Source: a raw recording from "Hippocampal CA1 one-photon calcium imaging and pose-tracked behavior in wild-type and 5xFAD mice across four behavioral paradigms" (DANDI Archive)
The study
The authors collected CA1 calcium recordings with tracked behaviour in wild-type and 5xFAD (Alzheimer's model) mice across open-field and contextual fear paradigms, some with saline or MK-801, for asking how CA1 cells represent place, movement, objects and context.

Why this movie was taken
It is one of many recordings, not chosen for what it shows. Wild-type male F54, 12 months old, freely explores a round 98 cm arena on day 1 of 3, with no injection that day (MK-801 group, injected on day 2). Dorsal CA1 is imaged through a GRIN lens; GCaMP6s brightens as calcium rises in active neurons. Left: fluorescence, fixed contrast. Right: local rise above each pixel's baseline (black 0 to white +20.3%), diffuse background removed, so field-wide changes show only on the left. The clip runs 0-59.43 s, starting 1 s into the session; 178 frames about 0.34 s apart, each averaging 10 camera frames; 2.53 µm per pixel. Video is motion-corrected by the authors; lossy compression leaves blocky texture. Behaviour is not shown. Scoring: centre 0-7.1 s, middle zone to 8.5 s, then by the wall; fastest about 4-16 s (7-14 cm/s), mostly 0-3 cm/s after 20 s; rearing 38.6-40.3 s.

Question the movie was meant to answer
Which places in the field show calcium rises, when, and do they relate to the mouse's movement, position or rearing?

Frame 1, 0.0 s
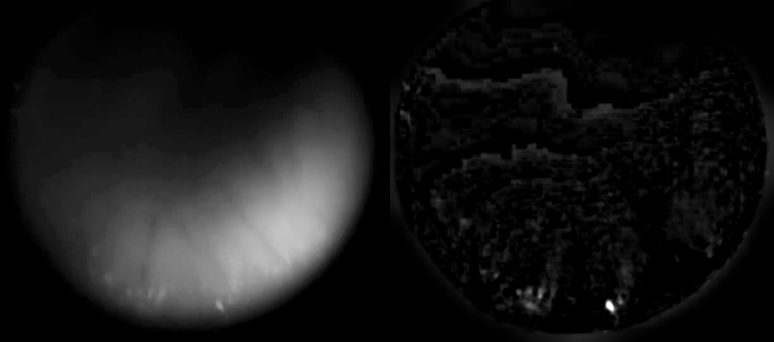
Neurons of dorsal CA1, presumably mostly pyramidal cells although the CAG promoter would also label others, are being filmed through a GRIN lens in a freely exploring wild-type mouse. In other recordings, CA1 pyramidal cells combine entorhinal and CA3 input and fire sparsely, often in bursts when the animal crosses a cell's place field. Each burst opens voltage-gated calcium channels, and GCaMP6s reports the calcium with a quick rise and a decay lasting about a second or more, so the signal outlasts the spikes. The recording asks whether such rises follow position, running or rearing.

With the mouse in the arena centre, a few neurons already have raised calcium. The strongest is a compact, soma-sized spot near the lens rim, well above its own baseline, and a looser cluster of weaker spots lies further along the same edge. Their bursts may have begun before the clip. The broad crescent of glow is probably pooled out-of-focus GCaMP fluorescence from somata and neuropil, crossed by thin dark lines that are probably blood vessels absorbing light. Few cells can be resolved there, and the dim remainder is uninformative rather than demonstrably silent; its step-like contours are compression, not calcium waves. One frame cannot link any of this activity to place or movement.

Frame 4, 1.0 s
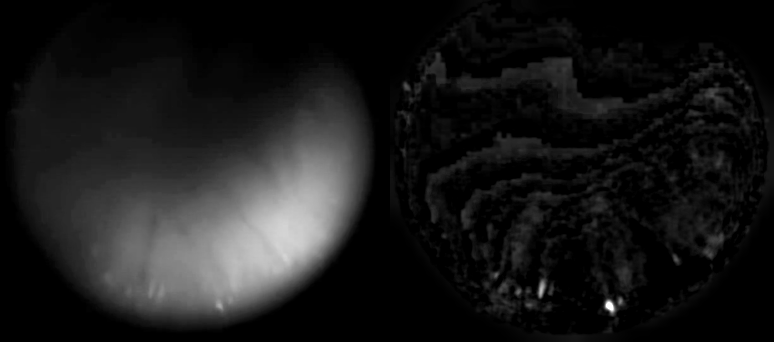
One neuron in the loose cluster near the lens rim fires a fresh burst. Its calcium climbs within about 0.3 s and then holds to 1.0 s, while its immediate neighbours stay weak or fade slightly. A rise this fast that stays elevated fits a short train of spikes letting calcium in through voltage-gated channels, with GCaMP6s slow to release it. The signal is stretched along the lens radius, probably by edge aberration in the GRIN lens, though a proximal dendrite could contribute.

A second, fainter site along the rim, beside the brightest tissue, also rises over 0.3-0.7 s and persists, so at least two separated cells are probably recruited within a second. The strongest neuron shows no clear decay, which suggests continued firing or slow indicator decay; its display is saturated, so small changes would be hidden. The mouse is still in the centre, before its fastest running, but single rises cannot establish place coding.

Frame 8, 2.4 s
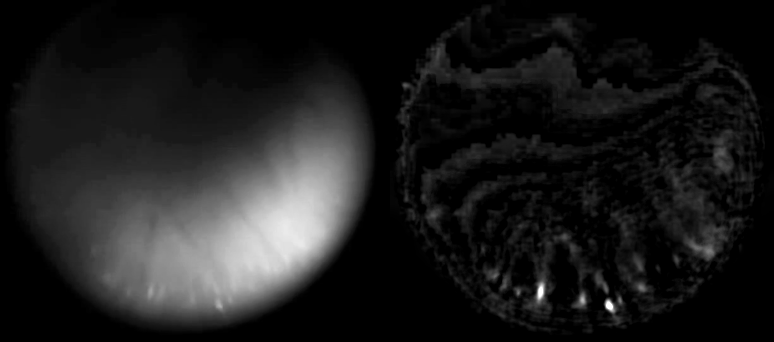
More CA1 neurons are being recruited while the mouse is still in the arena centre. The cluster neuron that fired at 1.0 s dims slightly, then climbs again from about 1.7 s to its highest level so far at 2.4 s. Decaying GCaMP6s cannot rise, so this cell has probably fired further spikes, adding calcium before the first load was cleared.

A small site beside the strongest neuron appears at 1.3 s and persists; it could be a neighbouring soma or that neuron's own dendrite. Another soma-sized site, between the two brightest cells, lights up only at 2.4 s, so its burst is provisional. The faint site beside the brightest tissue fades, as expected after a brief burst.

By 2.4 s the crescent also glows more strongly, with broad patches rising within it. Pooled neuropil and out-of-focus cells may be more active, but a slight focus shift or blood-volume change could do the same. Staggered onsets argue against one synchronous discharge, but do not show place coding.

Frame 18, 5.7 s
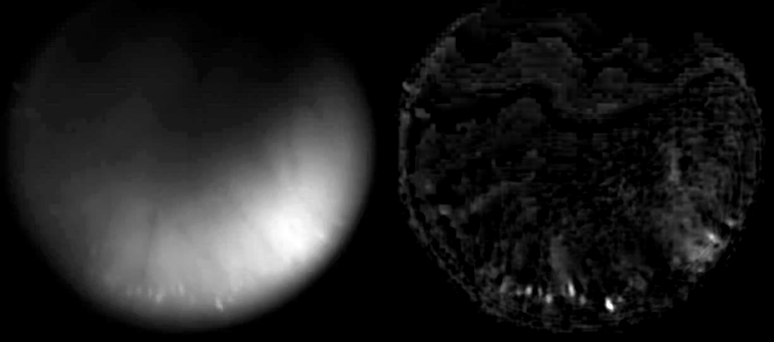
Activity passes between CA1 neurons near the lens rim instead of spreading as a wave. The cell provisionally recruited at 2.4 s strengthens by 3.0-3.4 s and then fades over about two seconds, confirming a real transient with GCaMP6s-like decay. The cluster neuron declines from about 3.4 s as an immediate neighbour rises, strongest near 4.7 s; another soma-sized site between the cluster and the fading cell appears at 5.0 s and brightens by 5.7 s.

Beside the brightest tissue, a compact site sharpens at 3.4 s, stays high to 5.0 s and then weakens. A diffuse streak running inward from it strengthens alongside, possibly dendrites or pooled neuropil. By 5.7 s the streak breaks up while the crescent brightens, so a focus shift may contribute.

The strongest neuron still looks bright, but its raw fluorescence has slipped by about a quarter since 1.0 s while the baseline-corrected signal stayed near its ceiling. A slow decay from activity that began before or around the clip's start fits this at least as well as continued firing. Onsets fall both before and after running speeds up near 4 s, giving no simple speed link.

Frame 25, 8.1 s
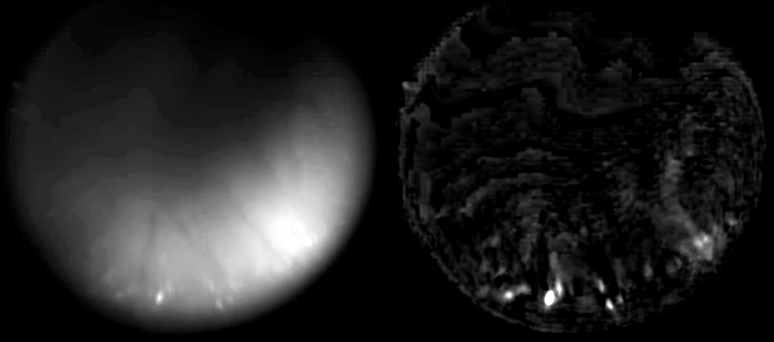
The strongest new burst so far comes from a neuron in the rim cluster: only weakly active at 5.7 s, it jumps at 6.0 s and saturates the baseline-corrected display by 6.4 s. Its raw fluorescence, which is not clipped, climbs until about 7.4 s, so the cell probably fired a train lasting well over a second, with GCaMP6s summing the calcium. A second site flanking it rises in the same step with a long inward streak, and both weaken by 8.1 s while the first neuron stays near its peak. The streak may therefore belong to the flanking cell's dendrites or to an out-of-focus source.

The cell that brightened at 5.7 s fades by about 6.7 s. Other cells join: one beside the original strongest neuron by 7.4 s, and another at the cluster's far end. The original neuron has lost about half its early signal.

The whole field also brightens by roughly a quarter, including the dim region without resolvable cells, as the mouse runs. Pooled activity, focus or illumination could do this; sideways tissue movement is too small to account for it. The large burst begins during fast running, before the mouse leaves the centre at 7.1 s; one passage cannot separate place from speed.

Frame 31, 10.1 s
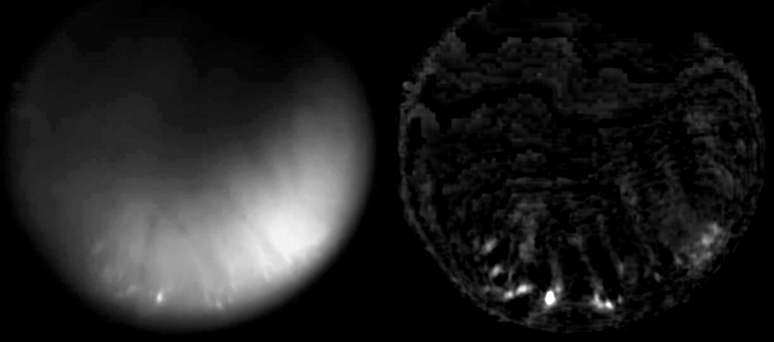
The neuron that burst at 6.0 s is already clearing its calcium, although the saturated display makes it look constant. Its raw fluorescence peaked near 7.4 s, just after the mouse left the centre, and has fallen smoothly to about 80% by 10.1 s. A train of spikes in the centre followed by slow clearance is enough to carry the signal across the middle zone to the wall. Its persistence is therefore not evidence for a broad place field or for running-linked firing, although some continued spiking is not excluded.

Its flanking cell fades faster, from about 8 s, as others join. Another cluster cell brightens from about 8.1 s. A site beside the original strongest neuron appears at 8.7 s and persists, while the one that rose there by 7.4 s weakens. Beyond the cluster's far end, two soma-sized sites emerge around 9.1-9.4 s and strengthen by 10.1 s, after the mouse reached the wall. That timing is suggestive, but one visit cannot show position tuning.

The field-wide glow is the brightest so far, about 30% above the first two seconds, while the mouse runs. The inward streaks alternate with dark bands along vessel lines, so focus or blood-volume change probably explains them better than the dendrites suggested earlier.

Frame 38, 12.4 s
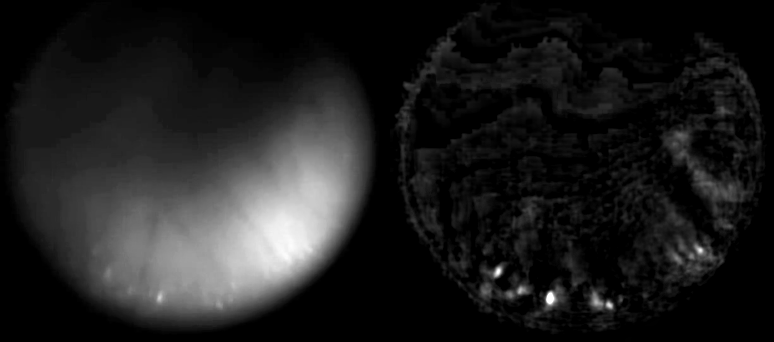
CA1 activity keeps changing hands while the mouse runs along the wall. The neuron that burst at 6.0 s still saturates the display, but its raw fluorescence has fallen to about two-thirds of its 7.4 s peak along one smooth decay. Slow clearance of a single large calcium load is thus the simplest reading, and the 40-80 cm of path covered meanwhile says little about where the cell was firing.

Beyond the cluster's far end, the two recently recruited cells separate: one fades by about 11.4 s, while the other dims and then climbs from 11.8 to 12.4 s, so it has probably fired again. Beside the original strongest neuron, the site recruited at 8.7 s peaks near 10.4-10.7 s and then weakens.

In the brightest tissue, the diffuse patch breaks up and two compact sites emerge by 11.4 s, with a third strongest at 12.4 s. Neighbouring cells may be firing, but broad bright and dark bands change beside vessel lines at the same time, so a focus shift may be revealing these cells. The tissue stays in lateral register to about 1 µm, which argues against cells sliding sideways.

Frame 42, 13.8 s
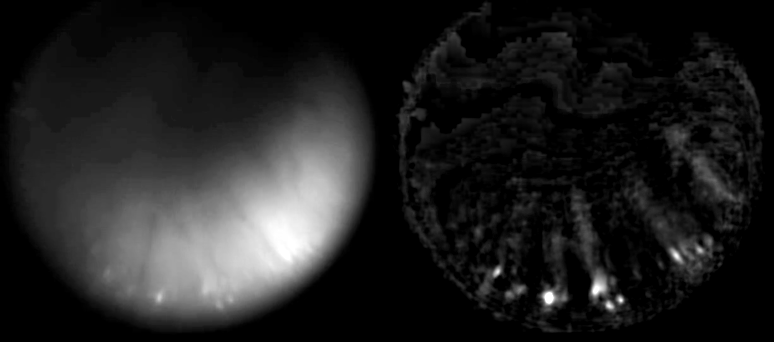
A burst of recruitment accompanies the fastest running in the clip so far, about 14 cm/s along the wall. Beside the original strongest neuron, a cell about 30 µm inward of the site that peaked at 10.7 s is silent to 12.8 s, rises by 13.1 s and is near its maximum at 13.4-13.8 s. The older site keeps fading meanwhile, so these are probably two cells and not one firing again. On the other side of the strongest neuron, a smaller cell rises from 12.8 s, while the strongest neuron between them changes little, so they are probably driven separately.

In the brightest tissue, the cell strongest at 12.4-12.8 s weakens as a neighbour a few somata away strengthens from 13.1 s. These opposite changes at stable positions favour real activity over the simple focus shift raised earlier, though small axial tissue movement could still contribute. Beyond the cluster's far end, the cell that fired again at 12.4 s fades.

The inward streak joining the steep riser could include its dendrites, but similar streaks appear elsewhere, including beside the still-saturated neuron, so shared tissue or blood-volume change remains likely. All these onsets occur during wall running, leaving place and movement confounded.

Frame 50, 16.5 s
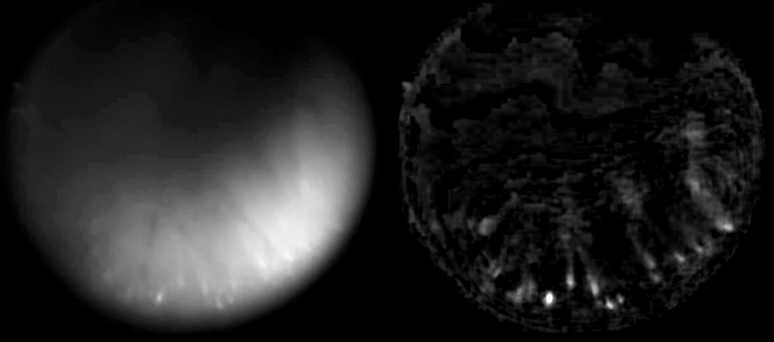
As the mouse's fast run ends, near 16 s, several CA1 neurons active during wall running lose calcium. The soma-sized neuron carrying the strong inward streak fades progressively after 14.1 s, and the cell at the opposite end of the rim group also weakens. Declines over one to two seconds fit reduced spiking, with calcium cleared from the cytosol and unbound from GCaMP6s. The neuron that burst at 6.0 s now shows a smaller bright core; its raw fluorescence is a little under half of its peak, continuing a decay that began before the run ended and so is not caused by slowing.

Other sites rise meanwhile: one at the outer edge of the brightest tissue builds from about 15.1 s to 16.5 s, and an elongated one beside the saturated neuron appears by 16.1 s. Firing is therefore not simply shutting off with running. However, the pooled glow dims and several spots become longer and narrower around 16.1 s, so a focus shift during slowing could produce some of these losses and gains. Their timing overlaps the speed change without isolating it from position.

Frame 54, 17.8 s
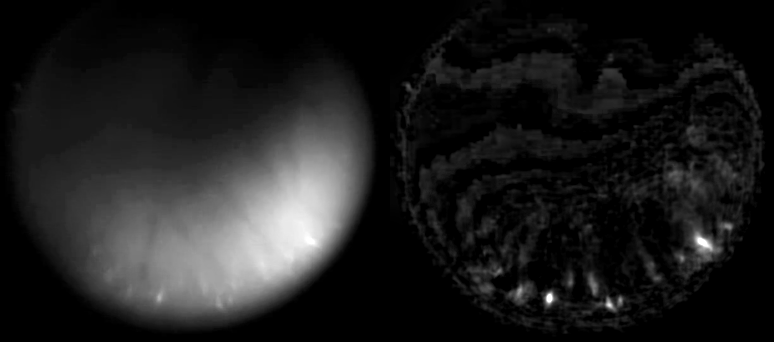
A neuron in the brightest tissue fires one of the strongest bursts so far, just after the mouse's fastest running has ended and while it is still by the wall. Its soma, barely raised at 16.5 s, becomes a compact calcium spot by 17.1 s, nears display saturation at 17.5 s, and its raw fluorescence is still climbing at 17.8 s. A climb over several frames suggests a train of spikes adding calcium faster than it is cleared. The cell also stands out in the raw fluorescence at a fixed place while cells on either side weaken, so a focus shift is an unlikely cause. Its radial elongation could be lens aberration or a proximal dendrite.

The site that had built up at the outer edge of this tissue fades, as do the elongated cells near the neuron that burst at 6.0 s. That neuron still looks bright, but in raw fluorescence it is down to about 40% of its peak. The losses fit reduced firing after running, but the new burst shows that slowing does not silence CA1 uniformly. A place field entered here or a speed-related input could each explain it.

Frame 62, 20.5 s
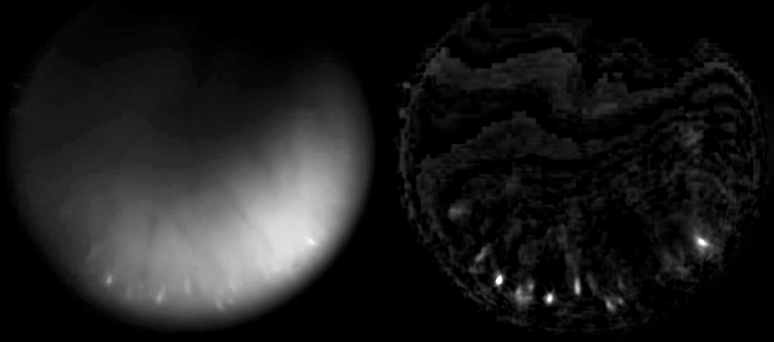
A second strong CA1 burst follows the one in the brightest tissue, in a soma-sized neuron further along the rim, past the cell that burst at 6.0 s. It is not distinguishable at 18.1 s, stands out in both raw and baseline-corrected fluorescence by 18.8 s, and stays high to 20.5 s, its raw signal slipping only slightly from a maximum near 19.1 s. Such a rise suggests a short spike train, with slow GCaMP6s decay extending it.

The neuron in the brightest tissue keeps gaining raw fluorescence until about 19.1 s, so its train probably lasted some two seconds; by 20.5 s it has fallen to about 80%, as expected when firing drops and calcium is cleared. The diffuse patch inward of it and the crescent also dim, so less pooled neuropil activity, or a focus or blood-volume change, may contribute.

Beside the neuron that burst at 6.0 s, an elongated site rises at 20.1-20.5 s as its neighbour fades, which a simple common dimming cannot explain. These bursts occur by the wall when running has slowed, so CA1 recruitment continues without fast movement, though position remains untested.

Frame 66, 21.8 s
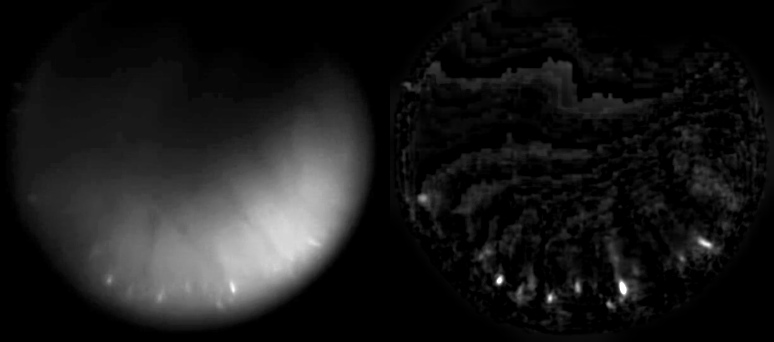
A third strong burst starts in a CA1 neuron between the cell that burst at 6.0 s and the brightest tissue. Its soma is barely detectable at 20.5 s, clear at 20.8 s, and from 21.2 s saturates the display, while raw fluorescence keeps climbing at 21.5 s and beyond, so repeated spikes probably add calcium faster than it is cleared. An inward streak strengthens in step with the soma while neighbouring streaks do not, so some of it may be this cell's dendrite or nearby neuropil, though lens aberration and out-of-focus light remain possible.

The neuron that burst at 6.0 s now drops visibly below the display ceiling. This is no new event: it has been decaying since about 7.4 s and is near a quarter of its peak. The elongated cell beside it fades too. The neuron in the brightest tissue stays raised but looks stretched, so slight tissue movement may contribute.

The mouse is now mostly at 0-3 cm/s by the wall, so this burst does not need fast running. Rest-related ripple input or a place field where the mouse lingers could drive it. A spot at the far rim at 21.8 s is provisional.

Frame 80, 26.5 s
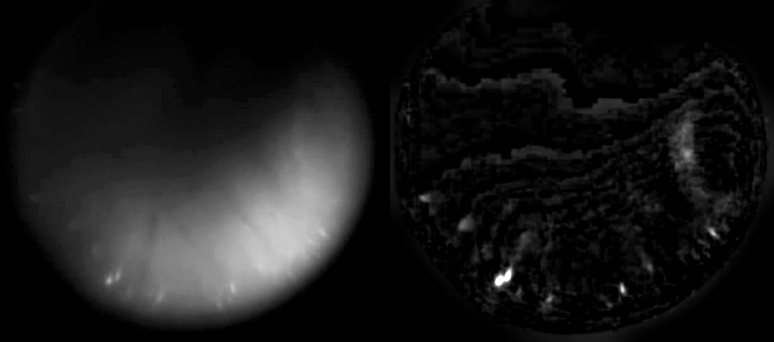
CA1 firing shifts to new neurons while the mouse lingers by the wall, mostly at 0-3 cm/s. The third-burst neuron dims from about 23.5 s, as expected when spiking drops and calcium clears. Its inward streak is almost gone by 24.2 s while the soma remains bright, so a dendritic origin is unproven.

In the brightest tissue, the earlier active cell fades as an adjacent one emerges at 23.5 s and peaks near 24.2-24.8 s. Both are briefly visible together, so this is a handover between cells, not one cell displaced. A band inward of the new cell later brightens as that soma weakens, favouring pooled neuropil, out-of-focus cells or a focus shift over its dendrite.

By 25.9 s, the second-burst neuron brightens again and an immediate neighbour joins it; both are stronger at 26.5 s in raw fluorescence too. Shared input is possible. The provisional far-rim spot persists for several seconds, supporting a real transient. All this precedes rearing and needs no fast running.

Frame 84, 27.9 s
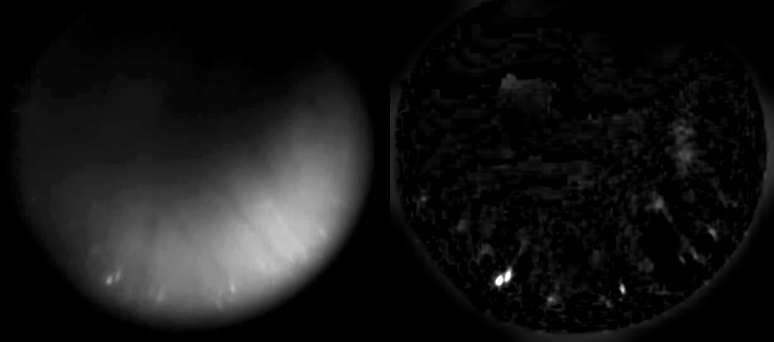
The two adjacent CA1 neurons past the cell that burst at 6.0 s look equally bright from 26.5 to 27.9 s, while most weaker sites decline. Both remain at or near display saturation with the mouse mostly slow by the wall, but their raw fluorescence peaked at 26.2-26.5 s and has already slipped to a little over 80%. A joint spike train that has ended, followed by slow calcium clearance, is therefore enough; shared input could explain the common onset.

In the brightest tissue, the recently active soma keeps dimming, and the diffuse band inward of it peaks near 26.9 s and is largely gone by 27.9 s. The far-rim spot fades too, ending its transient. The crescent also dims slightly and vessel shadows sharpen, so reduced pooled neuropil activity or a small focus or blood-volume change could contribute.

A faint site inward of the rim builds from 27.2 to 27.9 s with a thin line trailing toward the rim. It could be a cell with its process, but the line borders a dark, vessel-like strip, so a shifting vessel edge is equally plausible.

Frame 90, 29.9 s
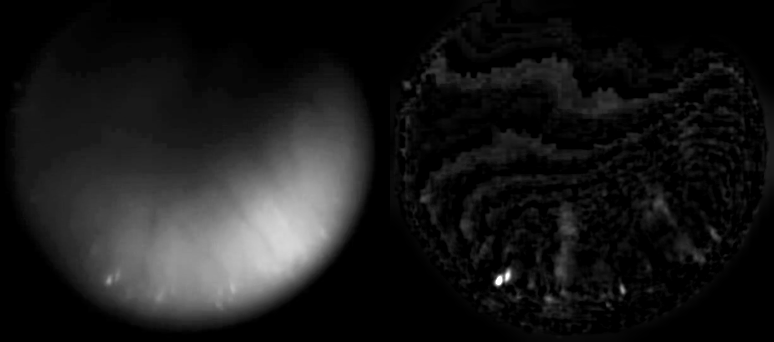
No new soma-sized burst stands out, and the adjacent pair of CA1 neurons still carries the strongest calcium signal more than three seconds after it rose, with the mouse mostly slow by the wall. Clearance has outpaced calcium entry in both since about 26.5 s: by 29.9 s raw fluorescence is near 80% of peak in the outer cell and 60% in the inner one. The smooth decline with no fresh rise gives no sign of renewed firing, and the smaller bright cores, especially the inner cell's, follow from it.

The pooled signal changes more: the crescent brightens from about 28.9 to 29.9 s, and a diffuse radial column emerges inward of the rim at 29.5 s and strengthens. It has no distinct soma, so neuropil or out-of-focus cells are plausible sources, as is less blood absorption or a focus shift. The broad contour bands are compression steps displaced by this brightening, not a calcium wave.

The faint inward site and its line sharpen at 28.9 s, then blur into a patch, weakening the idea of a single cell with its process.

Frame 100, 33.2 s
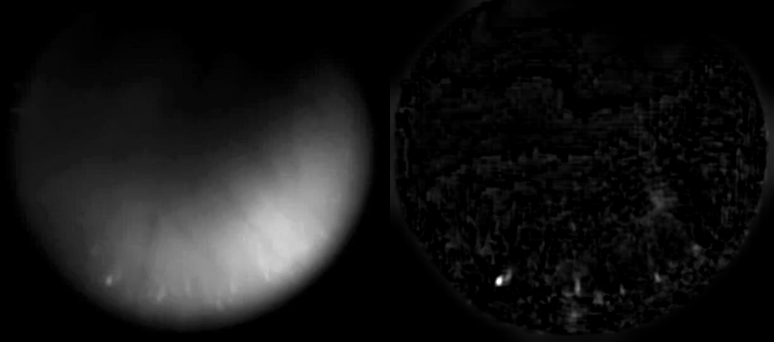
The adjacent pair of CA1 neurons separates because the two cells clear calcium at different speeds. In raw fluorescence the inner cell, decaying about twice as fast, is at roughly 30% of its peak by 33.2 s and the outer one at half. Both began falling together near 26.5 s, so this needs no change in their firing; unequal calcium loads, buffering or a little residual spiking in the outer cell could each set the difference.

Another rim neuron, between this pair and the brightest tissue, produces a clear transient. Absent at 29.9 s, it is visible at 30.2 s, strong by 30.6 s and fades gradually to 33.2 s. It occupies the position of the elongated cell that rose at 20.1 s, so this is probably the same neuron firing again. In the brightest tissue, two small sites stand out at 31.6 s, and both weaken by 33.2 s. The mouse is mostly slow by the wall and not yet rearing, so neither fast running nor rearing is required.

The diffuse column strengthens to 30.6-30.9 s, then largely disappears as the crescent dims. It starts before the new cell rises, favouring pooled neuropil, blood absorption or focus over that cell's dendrite.

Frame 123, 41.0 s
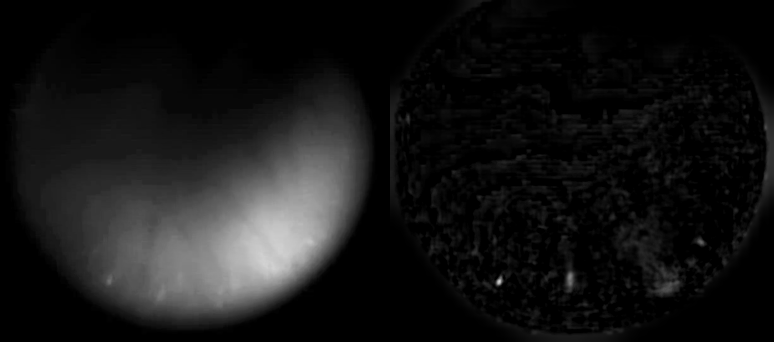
During the rear at 38.6-40.3 s, a CA1 neuron near the middle of the rim group gains calcium. Indistinct at 38.3 s and barely raised at 39.3 s, it is bright at 39.6 s, about a second after the rear began, and still raised at 41.0 s. Its position matches the elongated cell that fired near 16 s, as running slowed and without a rear, so it is unlikely to respond only to rearing. It lies about one soma from the cell active at 30.6 s, which fired again at 33.9 s and faded by about 37-38 s. A small site in the brightest tissue, where a neuron burst at 17 s, also reappears near 39.6-40.0 s.

The long inward column seen with the first cell mostly vanishes by 41.0 s while the soma-sized signal remains, so the column is more likely neuropil, blood absorption or focus than its dendrite. The field-wide glow brightens by about a tenth, already starting at 38.3 s, so postural movement could contribute; it changed at least as much at 29-31 s without a rear. One rear cannot establish tuning.

The pair's inner cell fades out by about 38 s. Its outer partner keeps the same slow decay through the rear, as expected of slow clearance unrelated to it.

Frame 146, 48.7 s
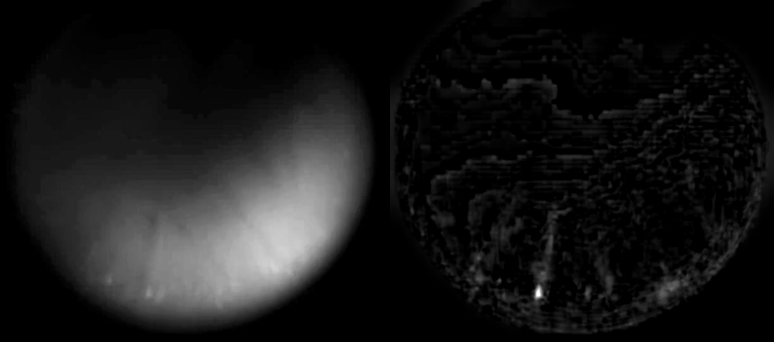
Activity moves to other CA1 neurons after the rear. The outer cell of the former pair is only a trace by 47.3 s, the tail of one smooth decline since 26.2 s. This shape fits a single large calcium load cleared with a time constant near 13 s, and does not need prolonged firing that suddenly stopped; the return to baseline also rules out permanently raised calcium.

The cell that rose around the rear dims by 43.6 s. Two neurons immediately beyond it rise together at 44.0 s and are strong to 45.0 s; the nearer, at the position already active at 20, 30 and 34 s, fades first, leaving its partner bright at 46.0 s and weak by 47.3 s. The common onset suggests shared input, and the staggered decline unequal bursts or clearance.

From 48.0 s another soma rises, between these cells and the former pair, and it nears display saturation by 48.7 s, standing out in raw fluorescence too. It lies within about 5 µm of the cluster neuron that fired at 1-3 s in the arena centre, so the same cell or a close neighbour is now active by the wall. Its inward streak is faintly present at 47.3 s, before the soma is distinct, and borders a vessel shadow, so focus or blood-volume change may contribute alongside any dendrite. None of these bursts needs rearing, and with the mouse mostly slow, fast running is probably not required.

